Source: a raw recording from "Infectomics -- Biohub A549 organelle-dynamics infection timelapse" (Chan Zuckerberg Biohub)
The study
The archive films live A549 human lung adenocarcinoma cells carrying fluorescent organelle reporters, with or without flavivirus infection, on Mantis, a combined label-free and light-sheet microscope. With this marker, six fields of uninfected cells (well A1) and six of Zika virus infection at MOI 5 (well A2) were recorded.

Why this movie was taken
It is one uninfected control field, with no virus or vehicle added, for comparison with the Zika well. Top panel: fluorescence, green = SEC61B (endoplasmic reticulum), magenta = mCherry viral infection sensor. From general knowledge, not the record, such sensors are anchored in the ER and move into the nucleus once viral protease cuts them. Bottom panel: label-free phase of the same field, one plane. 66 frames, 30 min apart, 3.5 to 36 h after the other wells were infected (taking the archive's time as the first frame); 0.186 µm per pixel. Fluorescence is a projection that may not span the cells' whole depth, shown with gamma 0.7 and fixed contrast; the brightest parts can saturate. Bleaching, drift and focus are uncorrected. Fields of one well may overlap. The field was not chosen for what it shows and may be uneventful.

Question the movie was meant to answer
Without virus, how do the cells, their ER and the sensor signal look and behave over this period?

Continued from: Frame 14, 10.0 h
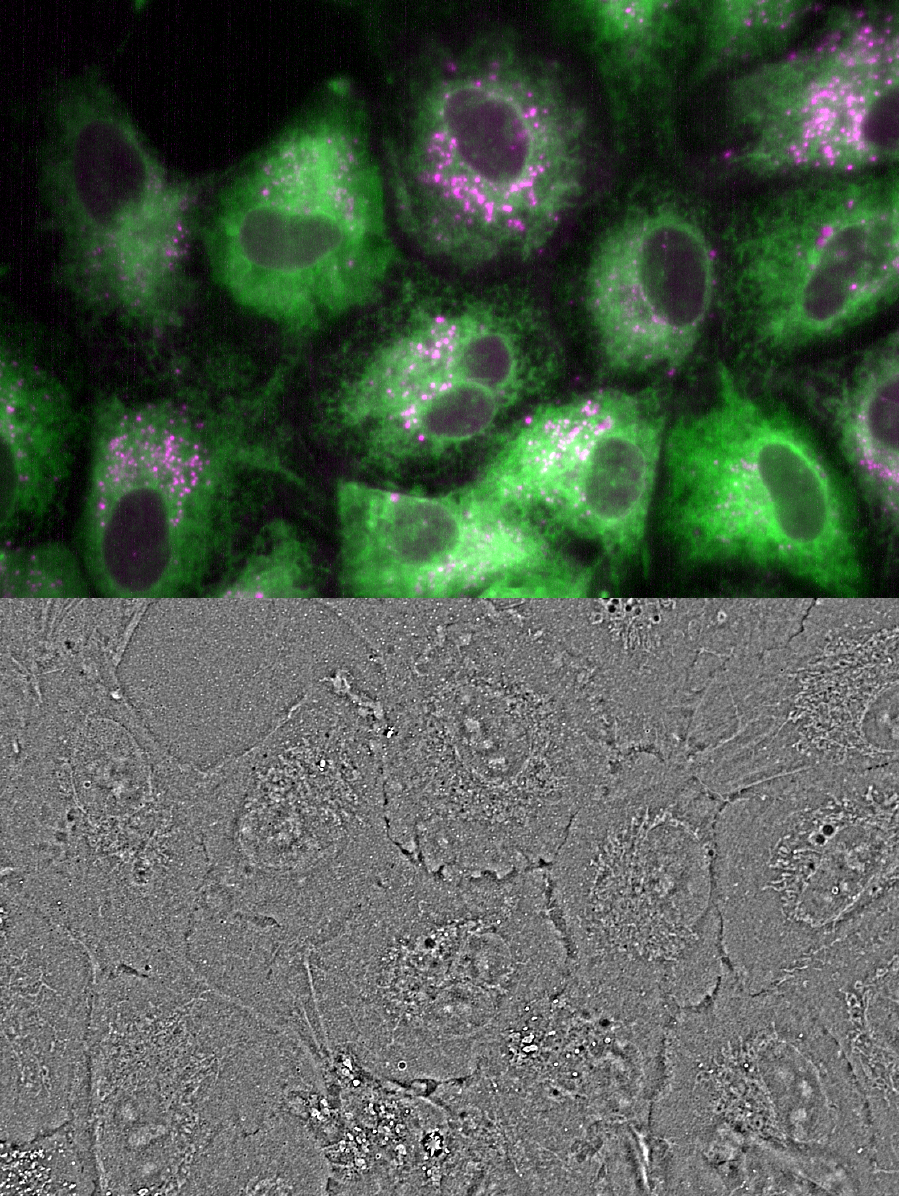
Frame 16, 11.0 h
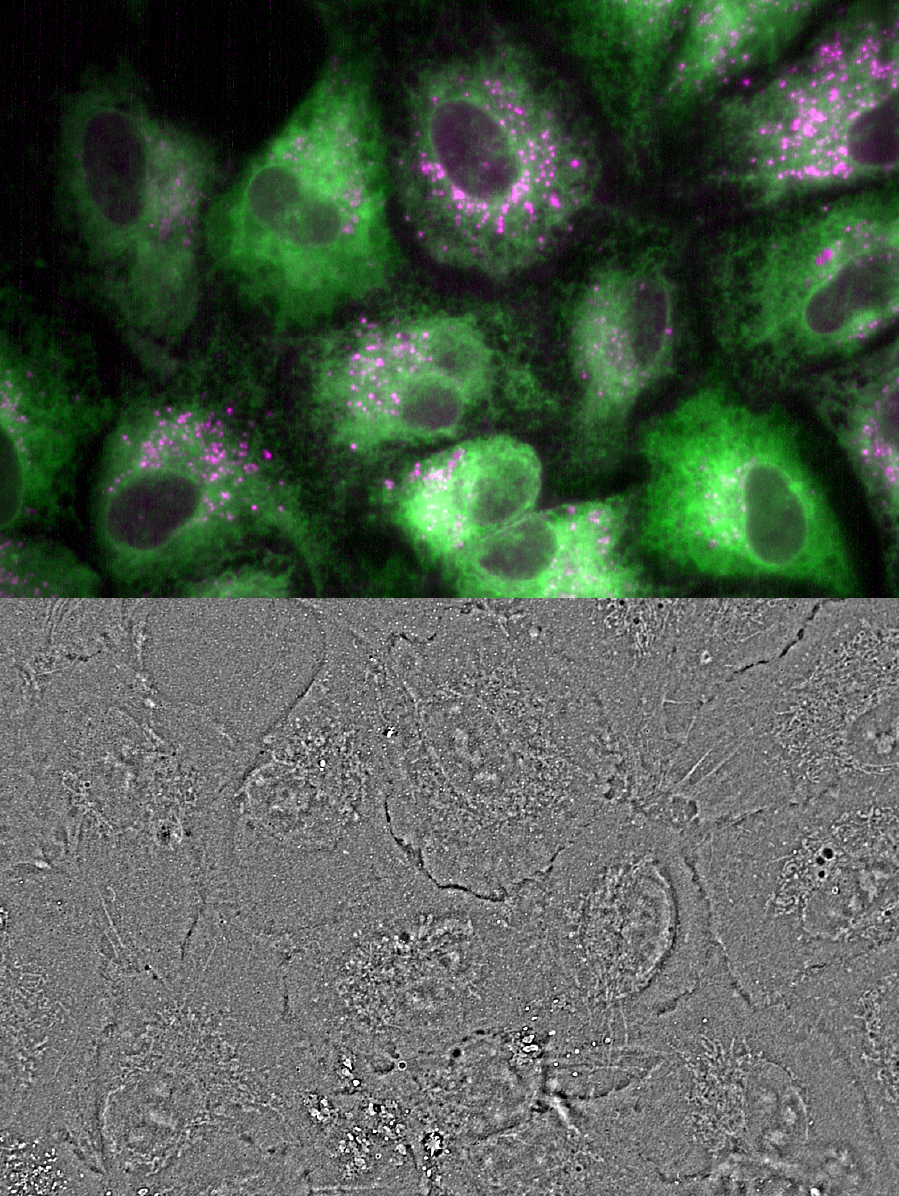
The two bright cells below the binucleate cell are sliding past each other in opposite directions. The upper one stretches into a diagonal wedge at 10.5 h, with a cleft opening between it and its partner, then is compact and rounded by 11.0 h, while the lower cell's nucleus travels the other way until the two nuclei lie side by side. In both, the ER-rich, sensor-puncta-bearing cytoplasm lies ahead of the nucleus, suggesting front-rear polarity, probably with actomyosin moving each body past a weak contact. The bright cell to their right replaces its ER spike with a broader margin facing the vacated space.

Above it, a paler cell extends ER toward the same space as its nucleus narrows from a wide oval, probably compressed by organelles or turned edge-on. The previously notched nucleus becomes distinctly two-lobed by 11.0 h, without visible mitosis, favouring deeper indentation over division. The lower-left cell's nucleus swings obliquely as its puncta spread.

Sensor puncta remain cytoplasmic, with no clear nuclear rise.

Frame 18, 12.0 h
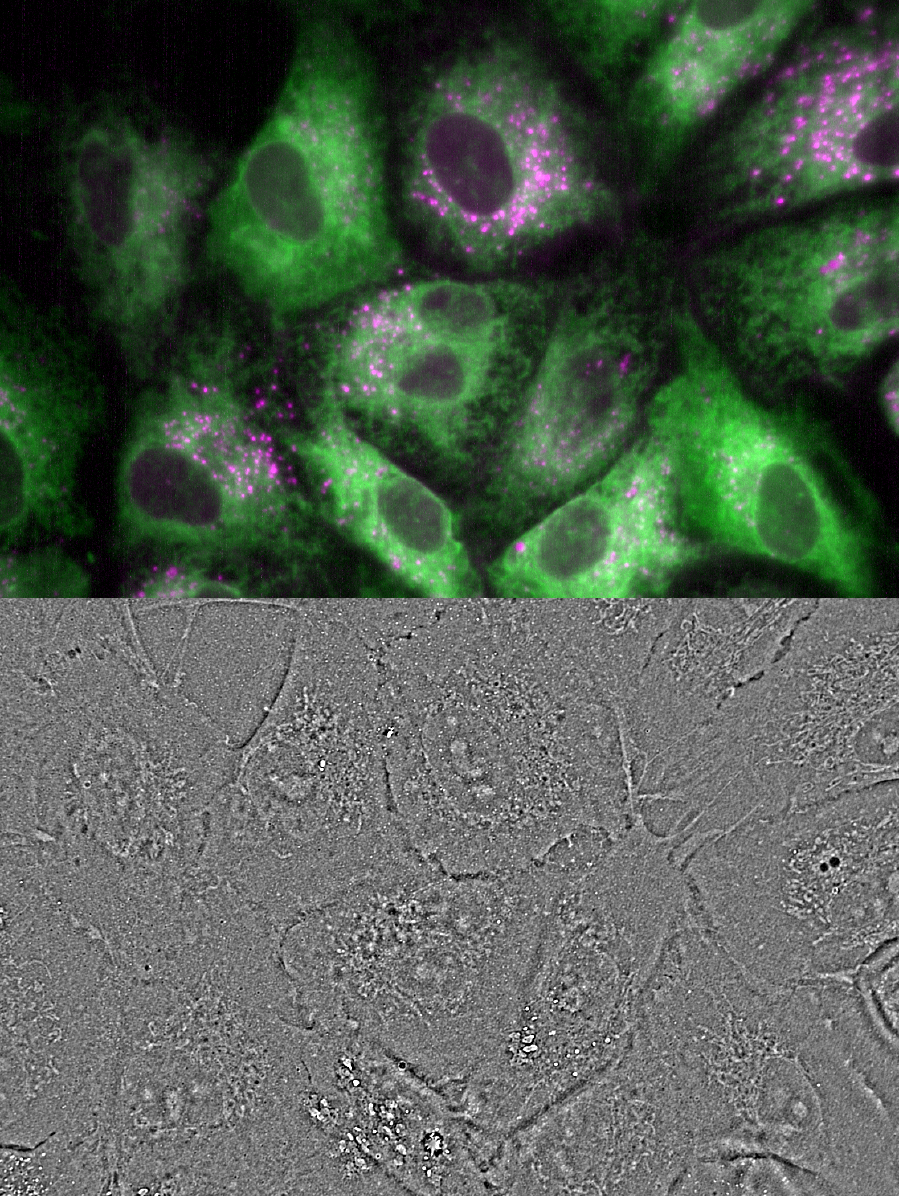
The two bright cells below the binucleate cell complete their separation. By 11.5 h their contact shrinks almost to a point as the left cell draws its ER into a diagonal wedge and the right cell lengthens the opposite way; by 12.0 h a V-shaped gap divides them. Each moves toward its puncta-bearing, ER-rich side, supporting the polarity I proposed. The paler cell spreads between them, its ER filling a broad margin along the right cell's straight border. Their other bright neighbour sends an ER-filled point upward beside it, so cells probably fill space as contacts release.

The two-lobed nucleus in the cell to the left of the large upper cell is one smooth oval by 11.5 h, strongly favouring reversible indentation over division. The binucleate cell keeps two nuclei, now more clearly separated by ER.

At the right edge, a cell contracts by 12.0 h behind a thick, curved phase border, perhaps rounding for mitosis or detaching; too little is in view to decide.

Sensor puncta shift with their cells, without clear nuclear entry.

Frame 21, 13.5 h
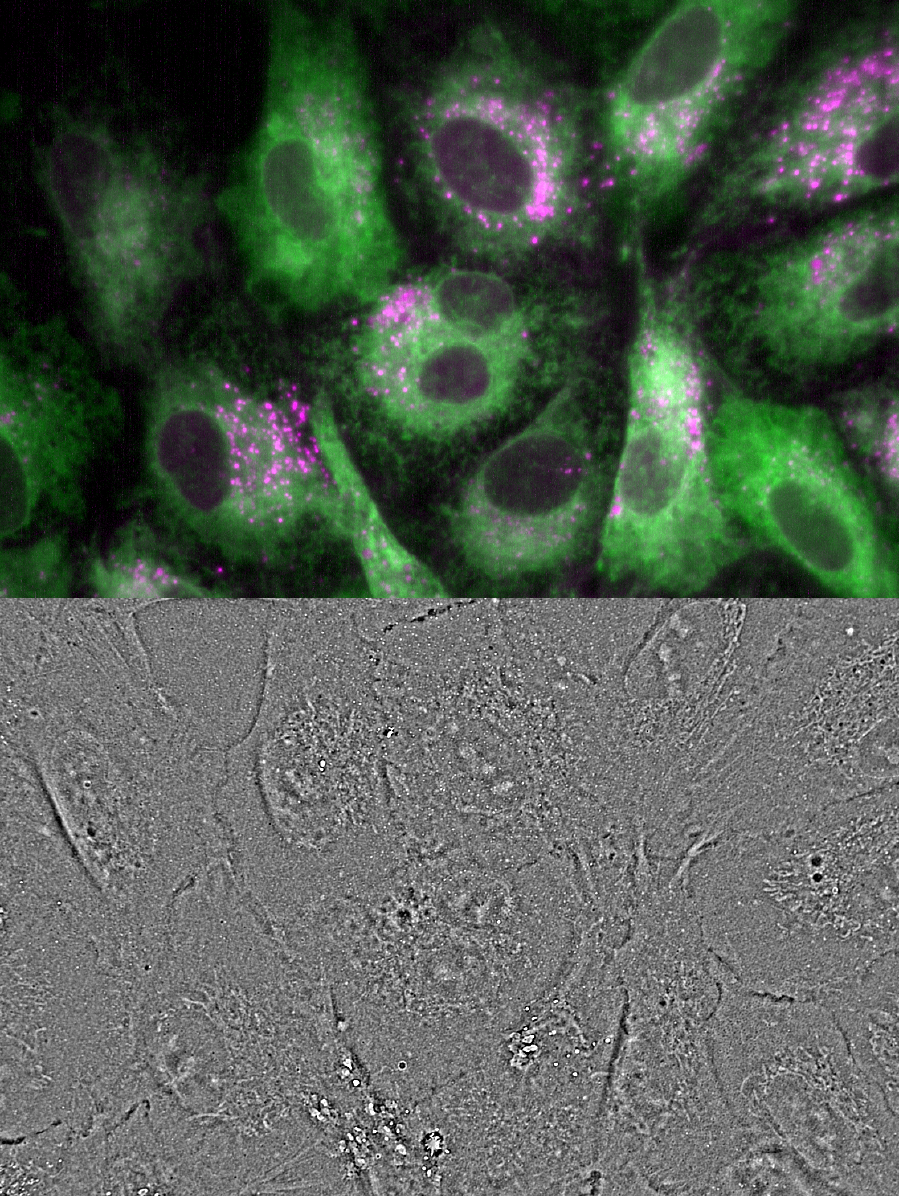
The bright pair keeps separating, but the left cell breaks my polarity rule. Its nucleus slides down and out of the field by 13.5 h while its ER and many sensor puncta trail as a narrowing tail, so the puncta-rich side does not reliably mark the front. The right cell turns upright, sending an ER-filled point toward the junction of several cells ahead of its nucleus.

The paler cell moves down into the gap. Its nucleus widens to a broad oval with ER massed below and a tapering strand above, suggesting that its earlier narrowing was reversible deformation or tilt. A few puncta align across the nucleus, probably over or under it, or in an envelope fold.

In the binucleate cell, puncta tighten beside the upper nucleus; in the large upper cell, they form a crescent, probably through microtubule transport. Diffuse nuclear sensor does not clearly rise.

At the right edge, the contracted cell's thick border is gone by 12.5 h, suggesting a brief contraction, although mitosis beyond the field cannot be excluded.

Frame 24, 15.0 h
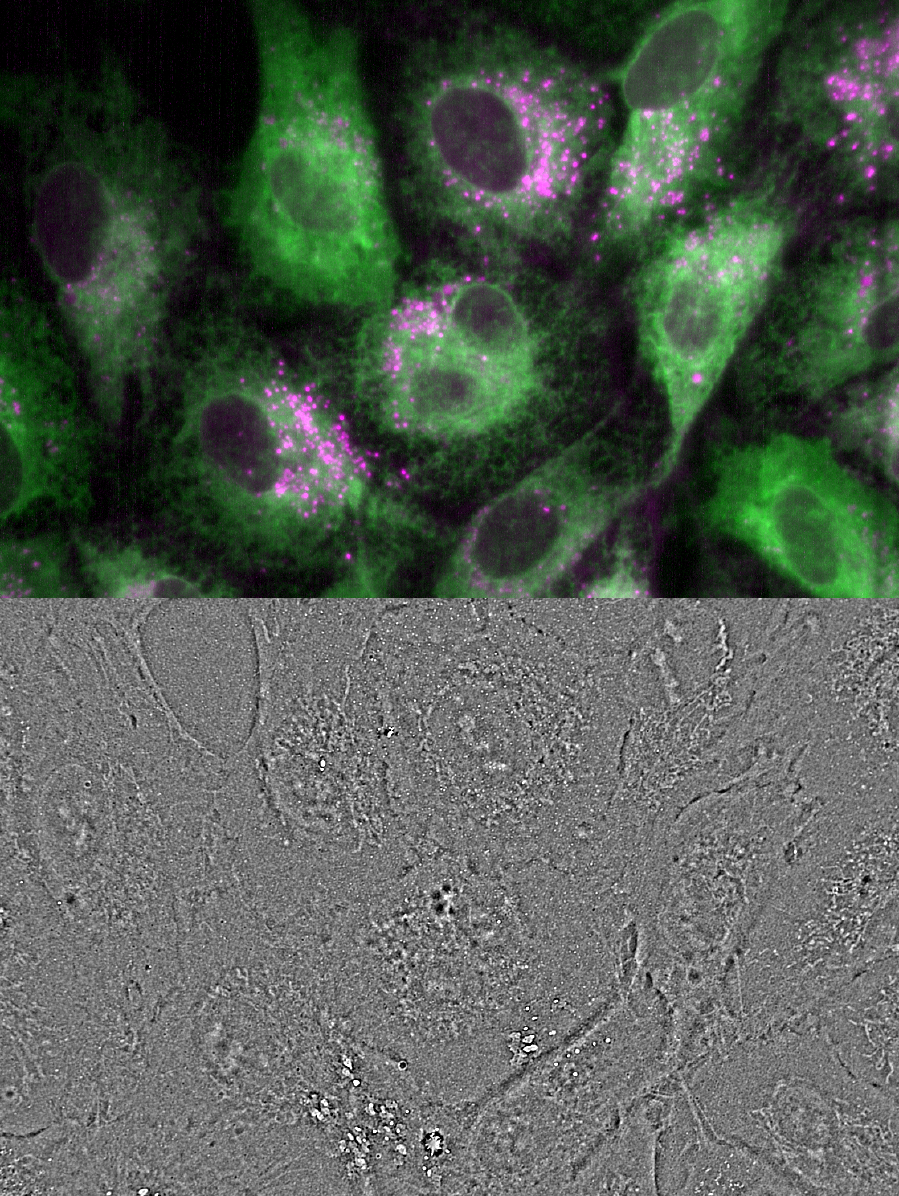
The right cell of the bright pair now migrates in a clear front-to-rear sequence. Its broad base narrows by 14.0 h and draws out into a thin tail by 15.0 h, while its nucleus advances roughly 30 µm behind a widening, ER- and puncta-rich front. This fits adhesion release and actomyosin contraction at the rear, with protrusion ahead. The puncta-rich side marks the front here, so the polarity holds for this cell but, after its former partner, not as a rule; one large punctum stays behind the nucleus throughout.

The partner's tail withdraws from the field, and the lower-left cell's nucleus and puncta shift toward that space. The paler cell tilts as it moves down, extending thin ER toward the migrating cell's tail. At the far left, a cell loses its thick phase edge and its nucleus becomes more distinct, suggesting flattening.

In the binucleate cell, phase-dark round bodies lie near the puncta cluster, compatible with vacuoles or lysosomes. Diffuse nuclear sensor does not clearly rise.

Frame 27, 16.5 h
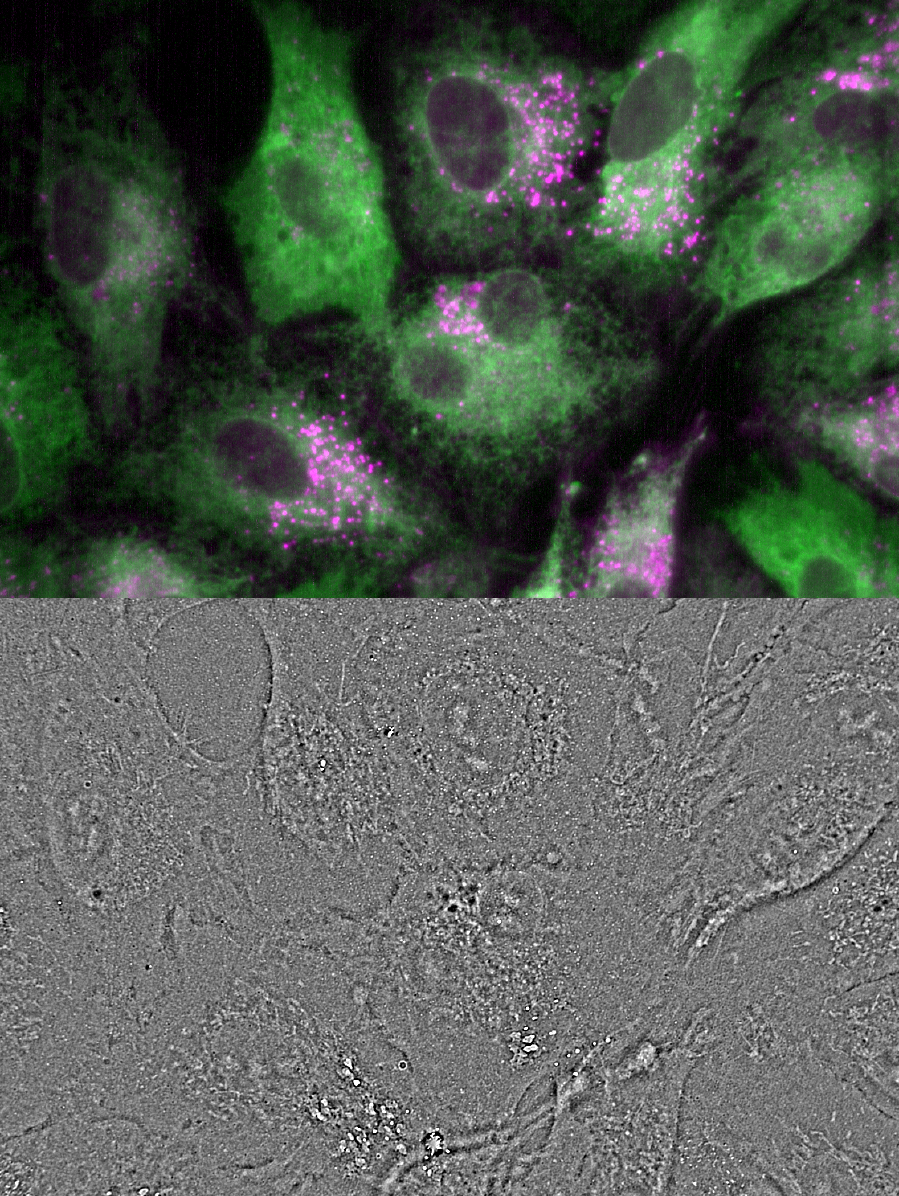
The multicellular junction below the migrating bright cell is coming apart, and its members pull back in different directions. The bright cell's tail shortens by 15.5 h, leaving several fine strands across the junction at 16.0 h that are mostly gone by 16.5 h. These were probably retraction fibres, snapped or withdrawn as adhesions failed. The cell then swings sideways and rounds out along one smooth phase edge. At its shortened rear, SEC61B resolves into coarse loops, perhaps ER gathered as the tail contracted. Its puncta become faint, through focus or dispersal, and its nucleus looks unevenly lobed, possibly indented.

The paler cell slides out of the field nucleus first, leaving a narrow spike, while a puncta-rich neighbour pushes a pointed process up beside it. The binucleate cell spreads lacy ER toward the opening gap, its nuclei now on the opposite side and its puncta compacted between them, suggesting polarisation toward free space.

Sensor puncta stay cytoplasmic. Diffuse nuclear sensor is steady in the binucleate and large upper cells, but in the lower-left puncta-rich cell it rises by roughly 40% from 15.0 h. SEC61B haze over that nucleus rises too, so focus may account for it and a true gain is unresolved.

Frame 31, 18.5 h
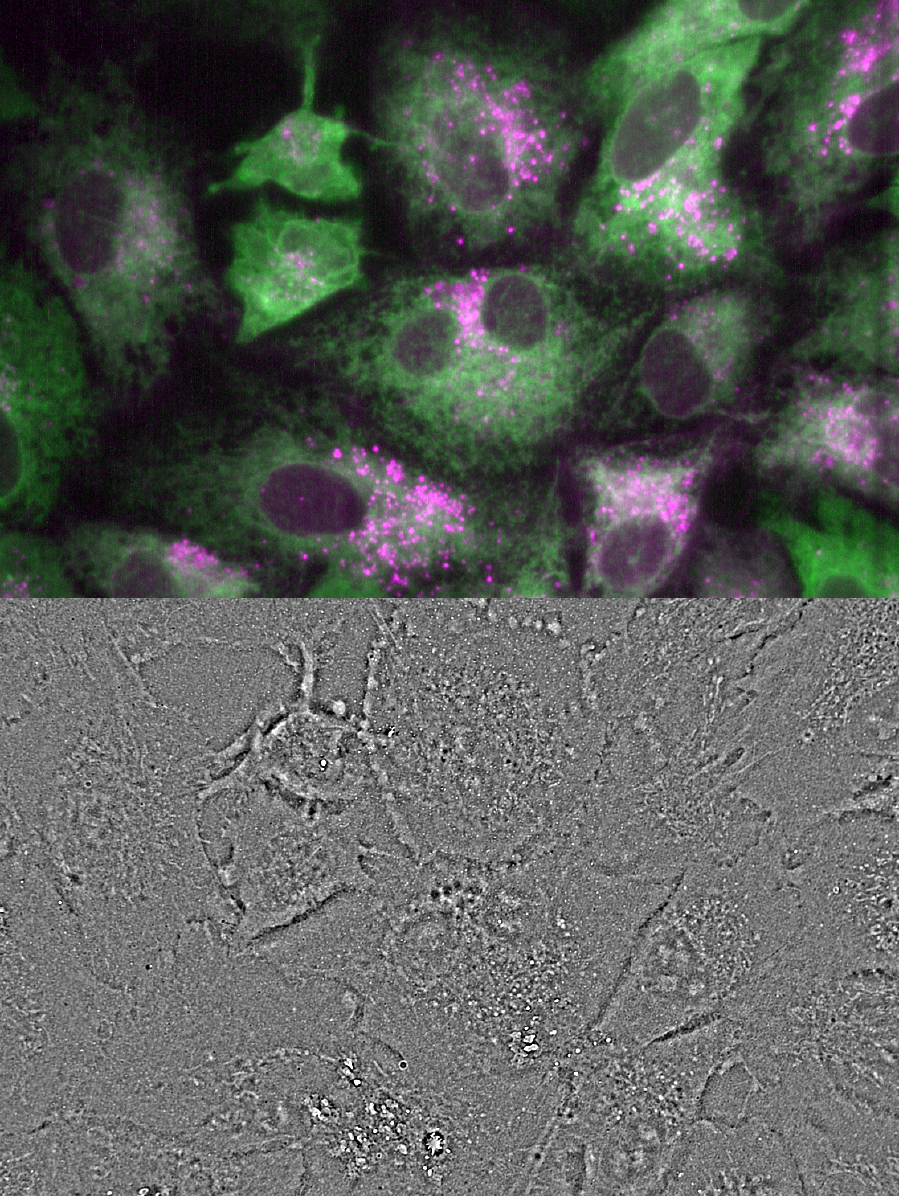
The bright cell beside the large upper cell divides, the first mitosis followed within this field. It is still flat with an elongated nucleus at 17.0 h. By 17.5 h it has pulled in its margins and lost its smooth nuclear outline; coarse SEC61B membranes and sensor puncta surround an ER-poor centre, probably chromosomes and spindle. It is rounded at 18.0 h, tethered by thin strands, and by 18.5 h a cleft separates two angular daughters. SEC61B already outlines a nucleus in the lower one, so its envelope is re-forming. Both inherit puncta, now clustered centrally, without clear diffuse nuclear sensor. Their compact shape strengthens the daughter interpretation of the first two small cells, without proving it.

Elsewhere, the migrating bright cell leaves the field, and a paler cell crawls into the space beside the binucleate cell, its nucleus rounding out as it spreads. The puncta-rich neighbour shortens its pointed process. The binucleate pair stays stable.

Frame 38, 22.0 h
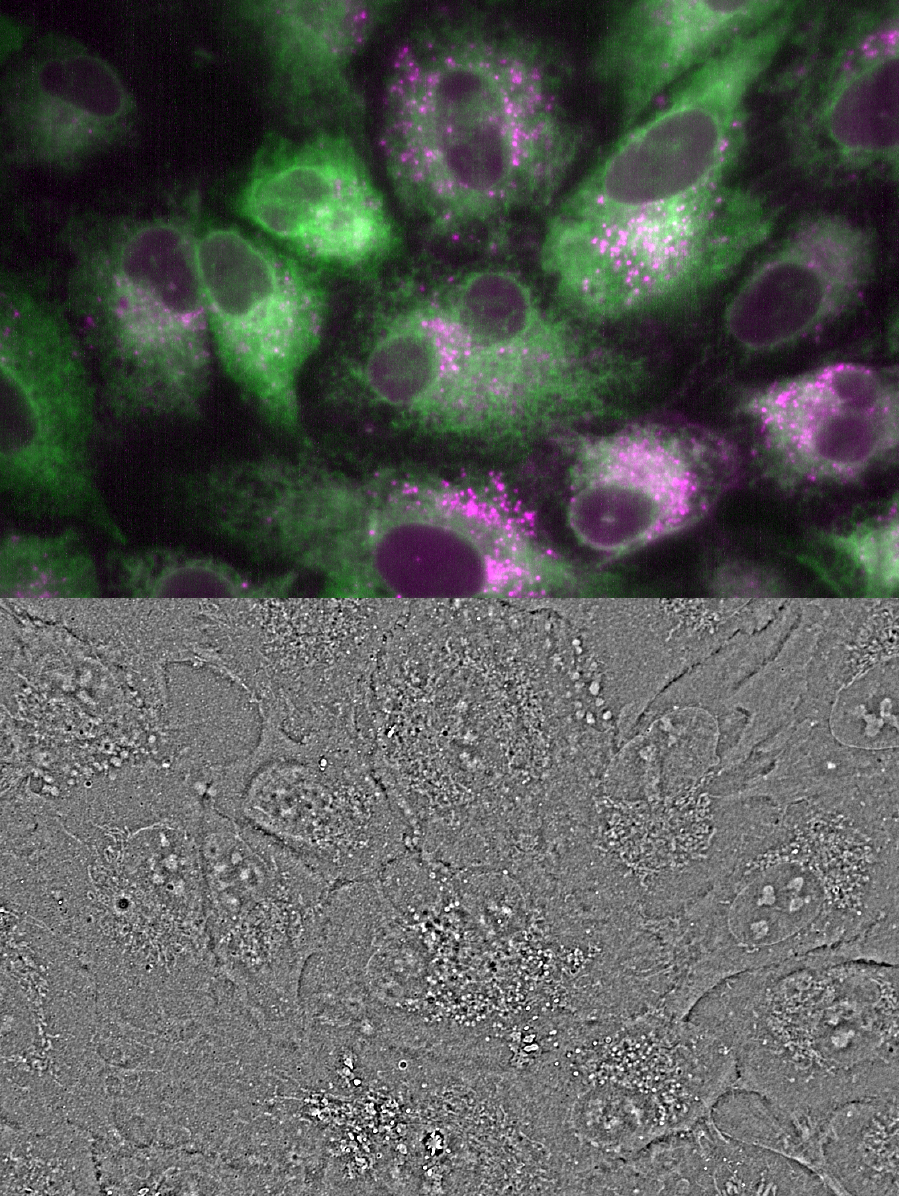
A second mitosis runs its course while the first pair of daughters returns to interphase. The pale left-hand cell is still flat with an oval nucleus at 18.5 h; by 19.0 h it has drawn in its margins and lost its smooth nuclear outline, with ER-poor patches probably marking condensed chromosomes. At 19.5 h it is a narrow, steep-edged body with a dark slit, perhaps a metaphase plate. By 20.0 h two flattening cells with faint SEC61B-lined nuclei occupy its place and the space above; they are probably its daughters, though cytokinesis fell between frames. Each carries far less sensor signal than its puncta-rich neighbours.

The first daughters both have nuclear envelopes by 19.0 h, then spread and polarise, with ER massed beside each nucleus.

The large upper cell's puncta spread around its nucleus, which appears divided into unequal lobes by 21.5 h; deep indentation, a vacuole or a separate small nucleus remain possible.

Nuclei look richer in sensor than before 18.5 h, but bare substrate brightened in that same frame, so most of this is imaging. With background removed, nuclear sensor does not rise in the large upper or binucleate cell. In the puncta-rich cell below the binucleate one it is over twice its 10 h level, although the cytosol has gained at least as much, which fits accumulation better than cleavage.

